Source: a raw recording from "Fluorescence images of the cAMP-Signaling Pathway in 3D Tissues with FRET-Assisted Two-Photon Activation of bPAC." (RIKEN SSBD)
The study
The authors fuse bPAC, a light-activated adenylyl cyclase, to mTFP1, a two-photon antenna that passes energy to bPAC by FRET (2pabPAC), with the aim of directing cAMP production to chosen cells. PKA activity is read with the FRET sensor Booster-PKA in MDCK cysts and mouse liver. Controls lack 2pabPAC or carry its Y72L mutant.

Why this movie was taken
It is one of several cyst recordings pairing local with whole-field light; some may reuse a cyst. This live MDCK (dog kidney) cyst carries Booster-PKA and 2pabPAC. Left: sensor brightness (grey). Right: smoothed acceptor/donor ratio over the baseline median, shaded by brightness, from blue (0.80) through cyan, green and yellow to red (1.35 or more); higher means more PKA activity. Channel identity is inferred. Two-photon imaging at 1040 nm; mean of 5 central planes 2 µm apart; 0.166 µm/pixel; a frame every 20 s. Frames 1-5: baseline, 0-80 s; 7-26: after local two-photon stimulation of 3 cells (per file name), 147-527 s; 28-37: after whole-field one-photon light (inferred blue), 573-753 s. Black frames 6 and 27 mark the pauses, when light was presumably given; exact times, doses and targets are unknown. No motion or bleaching correction, so the ratio may drift slowly.

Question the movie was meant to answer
Does PKA activity change after local and after whole-field light, and if so where and when?

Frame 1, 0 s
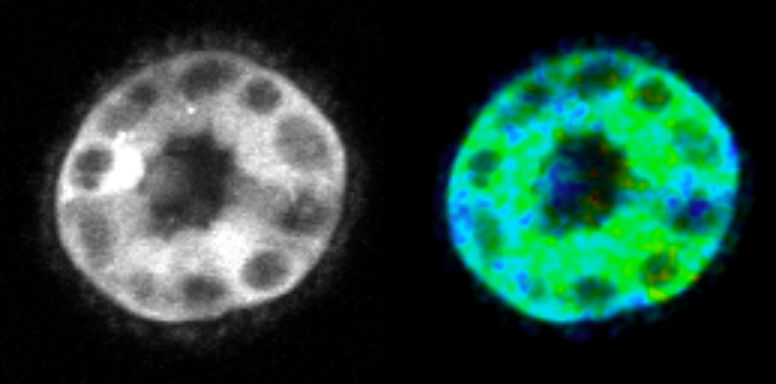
This MDCK cyst is a hollow ball of kidney epithelial cells, seen near its equator as a single layer of about ten around a fluid-filled lumen. Apical surfaces face the lumen and basal surfaces form the smooth outer contour. Booster-PKA fills the cytoplasm and is sparse in the nuclei, which appear as dark ovals mostly toward the basal side, so the ratio mainly reports cytoplasmic PKA. Expression varies: one cell is far brighter between its nucleus and the lumen, probably because it holds more sensor there.

When light activates bPAC, it makes cAMP from ATP. cAMP frees PKA's catalytic subunits, which phosphorylate the sensor and raise its FRET ratio; phosphodiesterases and phosphatases oppose this. The experiment asks whether exciting the mTFP1 antenna in three cells raises PKA activity only there, or also in neighbours, for instance if cAMP crosses gap junctions, and whether whole-field light then recruits the rest.

For now the epithelium is at rest: the ratio is near baseline in all cells, and no cell stands out as activated. One basal nucleus reads higher (about 1.08) and another lower (about 0.90), where sensor is dim. A single frame cannot tell noise from a fixed local offset, so neither is evidence of different PKA activity.

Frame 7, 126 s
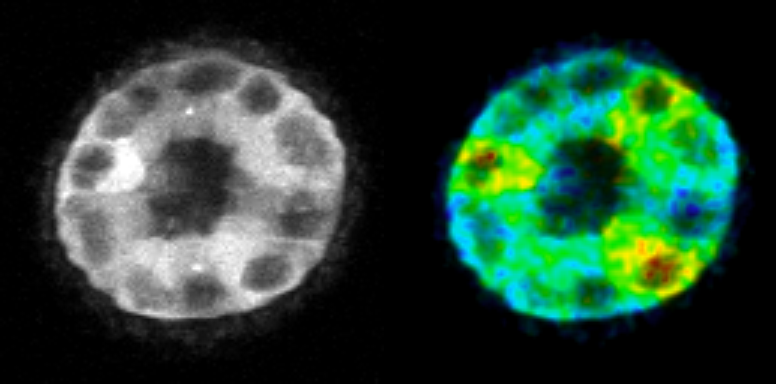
Three separate cells have now switched on PKA, presumably the three that received the two-photon light. Excited mTFP1 in them probably passed energy to bPAC, and the resulting cAMP freed PKA to phosphorylate Booster-PKA. All baseline frames were steady; in the first frame after stimulation the ratio is up by about 0.14 in the brightest cell and by 0.12 and 0.10 in two cells across the lumen. In each the rise reaches from the apical to the basal side and fades near the cell borders, as expected if soluble cAMP and PKA act through the whole cytoplasm of one cell.

The cell whose nucleus already read high looks strongest, but it started about 0.05 above the reference level throughout baseline; measured from its own start, the brightest cell rises most.

The other cells average only about 0.01 above their own baseline. The slight rise in two that border responders could be overlap in the averaged planes, so any cAMP crossing gap junctions is not yet enough to activate their PKA clearly. Responders dim by 5-7%, but one quiet cell dims as much, so dimming alone does not show FRET. Selective donor bleaching could also raise the ratio, but sister cysts without 2pabPAC show no such patches after this step.

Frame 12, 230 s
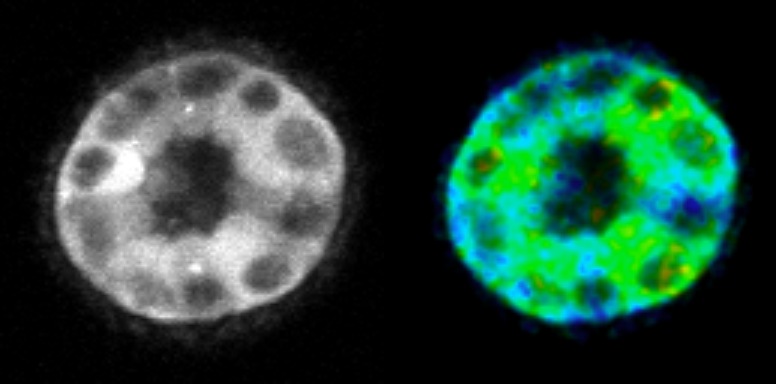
PKA signalling in the three responding cells is now winding down. Measured against each cell's own baseline, the rise is still strong one frame after the first, halves in about 80 s, and by now is down to roughly a third. The three fall at similar rates within the noise. The cell with the high nuclear patch still looks raised mainly because it started high; by this frame its own increase is the smallest of the three.

With the light off, bPAC itself should stop quickly: its activity decays with a time constant of about 10 s when expressed in frog oocytes (PMC8522238). Phosphodiesterases then probably clear the remaining cAMP, PKA's catalytic subunits rebind their regulatory subunits, and phosphatases strip phosphate from Booster-PKA. The ratio reports this last step, so cAMP may have fallen earlier.

The neighbours, averaged together, stay within 0.01 of baseline, with no delayed rise as the three decline. Any cAMP leaving the responders was probably too little, or degraded too fast, to activate PKA visibly next door. Nor is there the outward spread of PKA activation that prostaglandin E2 released by one MDCK cell can cause in confluent monolayers (PMC11496778). The reversal makes lasting donor bleaching an unlikely main cause of the earlier rise.

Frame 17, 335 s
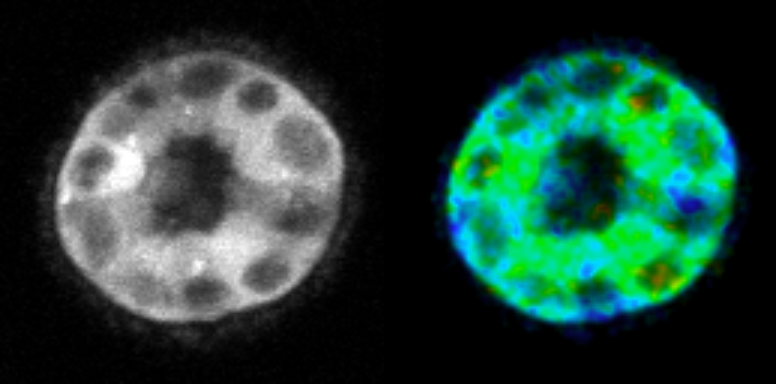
Two of the three stimulated cells return to rest, while the brightest cell, which had risen most, settles last. The other two are back within about 0.02 of their own baseline by 314 s, but the brightest cell's cytoplasm still sits about 0.04 above its own at 293-335 s, near a third of its peak. bPAC should be long inactive, so this tail probably reflects the last cAMP being cleared and phosphatases still working on phosphorylated Booster-PKA. The larger initial rise may account for part of it; the decay rates of the three overlap within error, so a slower shut-off in this cell is not shown.

The cell with the high nuclear patch keeps that patch although its cytoplasm is at rest, which supports a stable local offset rather than lingering nuclear PKA activity.

The neighbours show no wave of activation: their mean stays within 0.006 of baseline, so nothing indicates cAMP spreading through gap junctions at a level this sensor can report. The epithelium keeps its shape and lumen, so this brief PKA pulse caused no visible remodelling.

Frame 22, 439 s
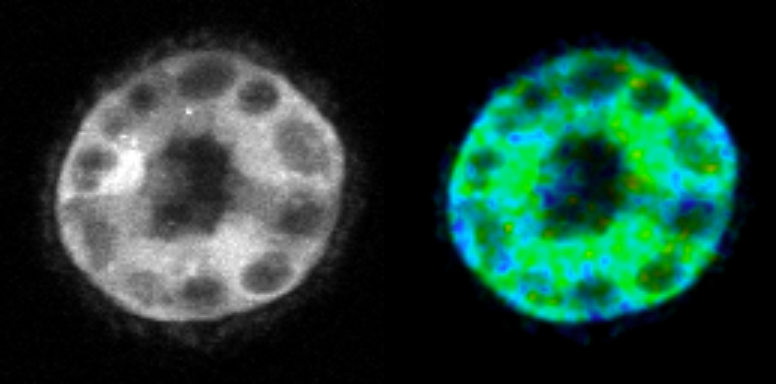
PKA signalling has settled back to rest across the epithelium. The brightest cell, the last to recover, loses its remaining 0.02-0.03 of ratio and comes within about 0.01 of its baseline by 439 s; the other two stimulated cells are at or slightly below theirs, with no second pulse. Cyclase activity and phosphodiesterases, and likewise PKA and phosphatases, are probably again in balance at low cAMP.

No neighbour shows a sustained rise, even minutes after the pulse. Small differences between frames are within flicker or slow drift. Any cAMP that crossed gap junctions therefore stayed below what Booster-PKA can show. The nucleus that read high from the start reads a little lower in the later frames, but sensor is too sparse there to tell a real fall from noise.

Repeated 1040 nm imaging causes no progressive activation, so the imaging light itself probably drives bPAC little; a weak drive hidden by slow drift cannot be excluded. The flat signal does not by itself show whether these cells remain responsive.

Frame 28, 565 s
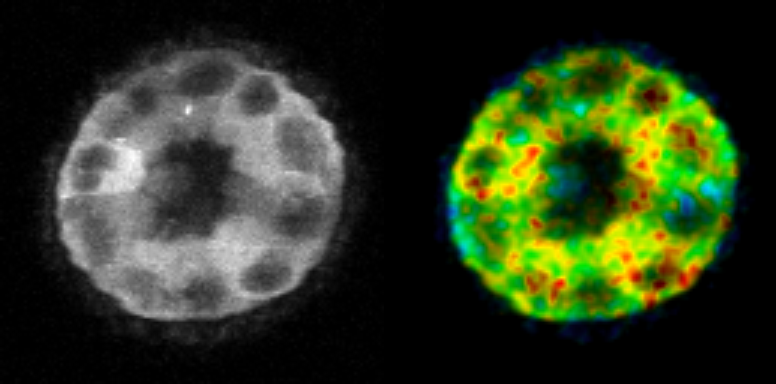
Whole-field light has now switched on PKA across the epithelium. Until 523 s every cell rests near baseline; in the first frame after the pause, the ratio is up by 0.13-0.19 in every cell measured, from apical to basal side. One-photon light probably excites bPAC directly in every cell, raising cAMP everywhere and freeing PKA to phosphorylate Booster-PKA. The rise happened during the pause, so no order of activation among cells can be read.

The neighbours' response shows that their pathway and sensor work. Their earlier silence therefore probably reflects confined light and little effective cAMP spread, rather than inability to respond. The three stimulated cells also rise again, so the first pulse did not exhaust them.

The cell next to the brightest one and the cell with the low nuclear patch reach lower ratios mainly because they started low; their increases are close to those of the rest. Sensor brightness falls by about 10% across the cyst, fitting higher FRET. In sister cysts without 2pabPAC the same step leaves the ratio flat and dims the sensor by only about 1%, so neither bleaching nor the light alone is likely to explain the rise.

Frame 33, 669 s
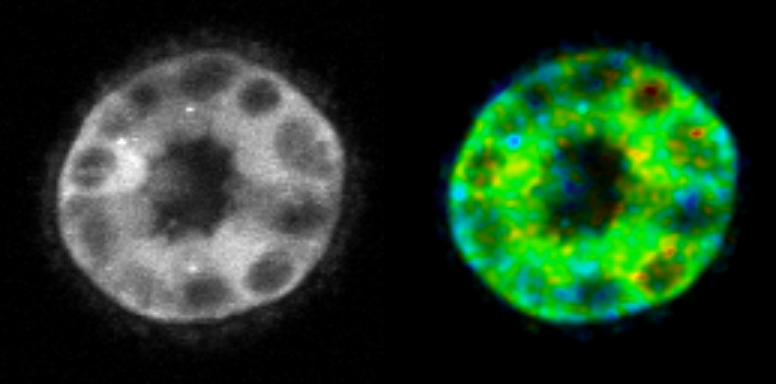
PKA signalling is now winding down across the whole epithelium. The ratio barely falls by 586 s, drops clearly by 628 s, and by 669 s the cyst's mean rise is down to about half its peak. Cells decline together rather than as a wave, and none is back at rest: the brightest cell and its neighbour on one side are still about 0.1 above their own baselines, while two cells further round the basal contour are lowest, at about 0.03-0.05. The cell with the high nuclear patch still looks high partly because it started high.

With bPAC probably inactive again, phosphodiesterases and phosphatases would be outpacing cAMP production and PKA. Half of the rise is lost in about 100 s, against about 80 s after local light, mainly because it starts to fall later. A larger cAMP load would do this, and so would the loss of quiet neighbours as sinks for cAMP. With unknown doses the movie cannot separate these, but a decline with every cell loaded shows that the epithelium can end the pulse without unstimulated neighbours to drain into.

The reversal, with sensor brightness recovering slightly as the ratio falls, argues against lasting bleaching as the main cause of the rise.

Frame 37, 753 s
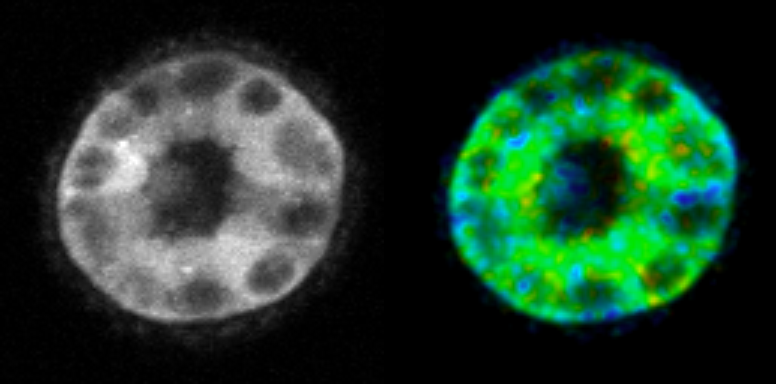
PKA signalling is in its slow tail across the epithelium and has not fully returned to rest. The cyst's mean rise shrinks from about half its peak at 669 s to just over a quarter at the end, and the scattered high patches thin out. As after the local pulse, the last cAMP is probably being cleared while phosphatases finish stripping phosphate from Booster-PKA.

The remaining rise, about 0.04 above the level just before whole-field light, is present in nearly every cell. It is unlikely to be drift, because in sister cysts without 2pabPAC the ratio drifts slightly down over the same period. It therefore probably marks sensor that is still phosphorylated. The cells still settle together, and the low nuclear patch stays low, in keeping with its offset at baseline. Sensor brightness ends about 7% below its level before whole-field light, the same loss as in cysts without 2pabPAC, so the sharper dimming at the peak was mostly reversible, as higher FRET would be.

The cyst keeps its lumen and its outline, its area within about 1% of the start, so neither pulse caused visible remodelling. Overall, local light raised PKA in three cells and reversed, and whole-field light raised it in all cells measured and had largely reversed when recording stopped.

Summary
In this MDCK cyst, a single layer of kidney epithelial cells surrounds a fluid-filled lumen. Light-activated bPAC makes cAMP, which frees PKA to phosphorylate Booster-PKA and raise its ratio; phosphodiesterases and phosphatases reverse this. The cells rested through the baseline frames (0-80 s). In the first frame after local light (label 126 s, acquired at 147 s), PKA activity was up in three separate cells: by about 0.14 in the brightest one and 0.10-0.12 in two across the lumen. It halved in about 80 s; two cells were back at rest by label 314 s and the brightest by about 440 s. The epithelium then stayed near rest until whole-field light. In the next frame (label 565 s, acquired at 573 s), PKA was up by 0.13-0.19 in every cell measured, including the first three. It fell together across the cyst to about half by 669 s and to just over a quarter of its peak at 753 s. The cyst kept its outline and lumen, so neither PKA pulse caused visible remodelling.

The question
Yes: PKA activity rises after both stimuli, and the movie answers when and where clearly at cell level. After local light, frame 7 shows three responders against quiet neighbours, and frames 8-22 show the return to rest without a clear neighbour response. After whole-field light, frame 28 shows activation in all cells measured, and frames 29-37 show a decline that is not quite complete. The answer is partial in three respects. Both rises happened during pauses, so onset and order are hidden. The targets are unmarked, so matching responders to stimulated cells relies on the file name. This movie alone cannot assign the rises to 2pabPAC; two companion cysts without it show no rise after either step, which supports that reading, but the Y72L control was not examined here.

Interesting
1. Neighbours stayed quiet after local light, within about 0.01 on average, but responded to whole-field light. Effective cAMP spread through gap junctions may therefore be small, because of weak coupling or rapid breakdown. The silence is fairly certain, its cause is not. A cAMP sensor, dye-coupling measurements and phosphodiesterase inhibition would test this.

2. bPAC loses its activity with a time constant of about 10 s in frog oocytes (PMC8522238), yet the PKA signal took about 80 s to halve after local light and about 100 s after whole-field light. Clearing cAMP or dephosphorylating the sensor, rather than bPAC shut-off, probably sets the duration. The slower start after whole-field light could come from a larger cAMP load or from neighbours no longer acting as sinks. Confidence is moderate for the first point and low for the second, since doses are unknown. Matched doses with phosphodiesterase or phosphatase inhibitors would identify the limiting step.

3. After local light, the brightest cell rose most and settled last, although a cell with a high starting ratio looked stronger. This could reflect a larger light dose, more 2pabPAC, or less phosphodiesterase or phosphatase. Confidence is low, because the decay rates of the three cells overlap within error and sensor amount differs. After whole-field light the increases were similar in all cells, so the unequal ratios then came mostly from starting offsets. Repeated uniform doses, per-cell baselines and 2pabPAC measurement would help separate these.

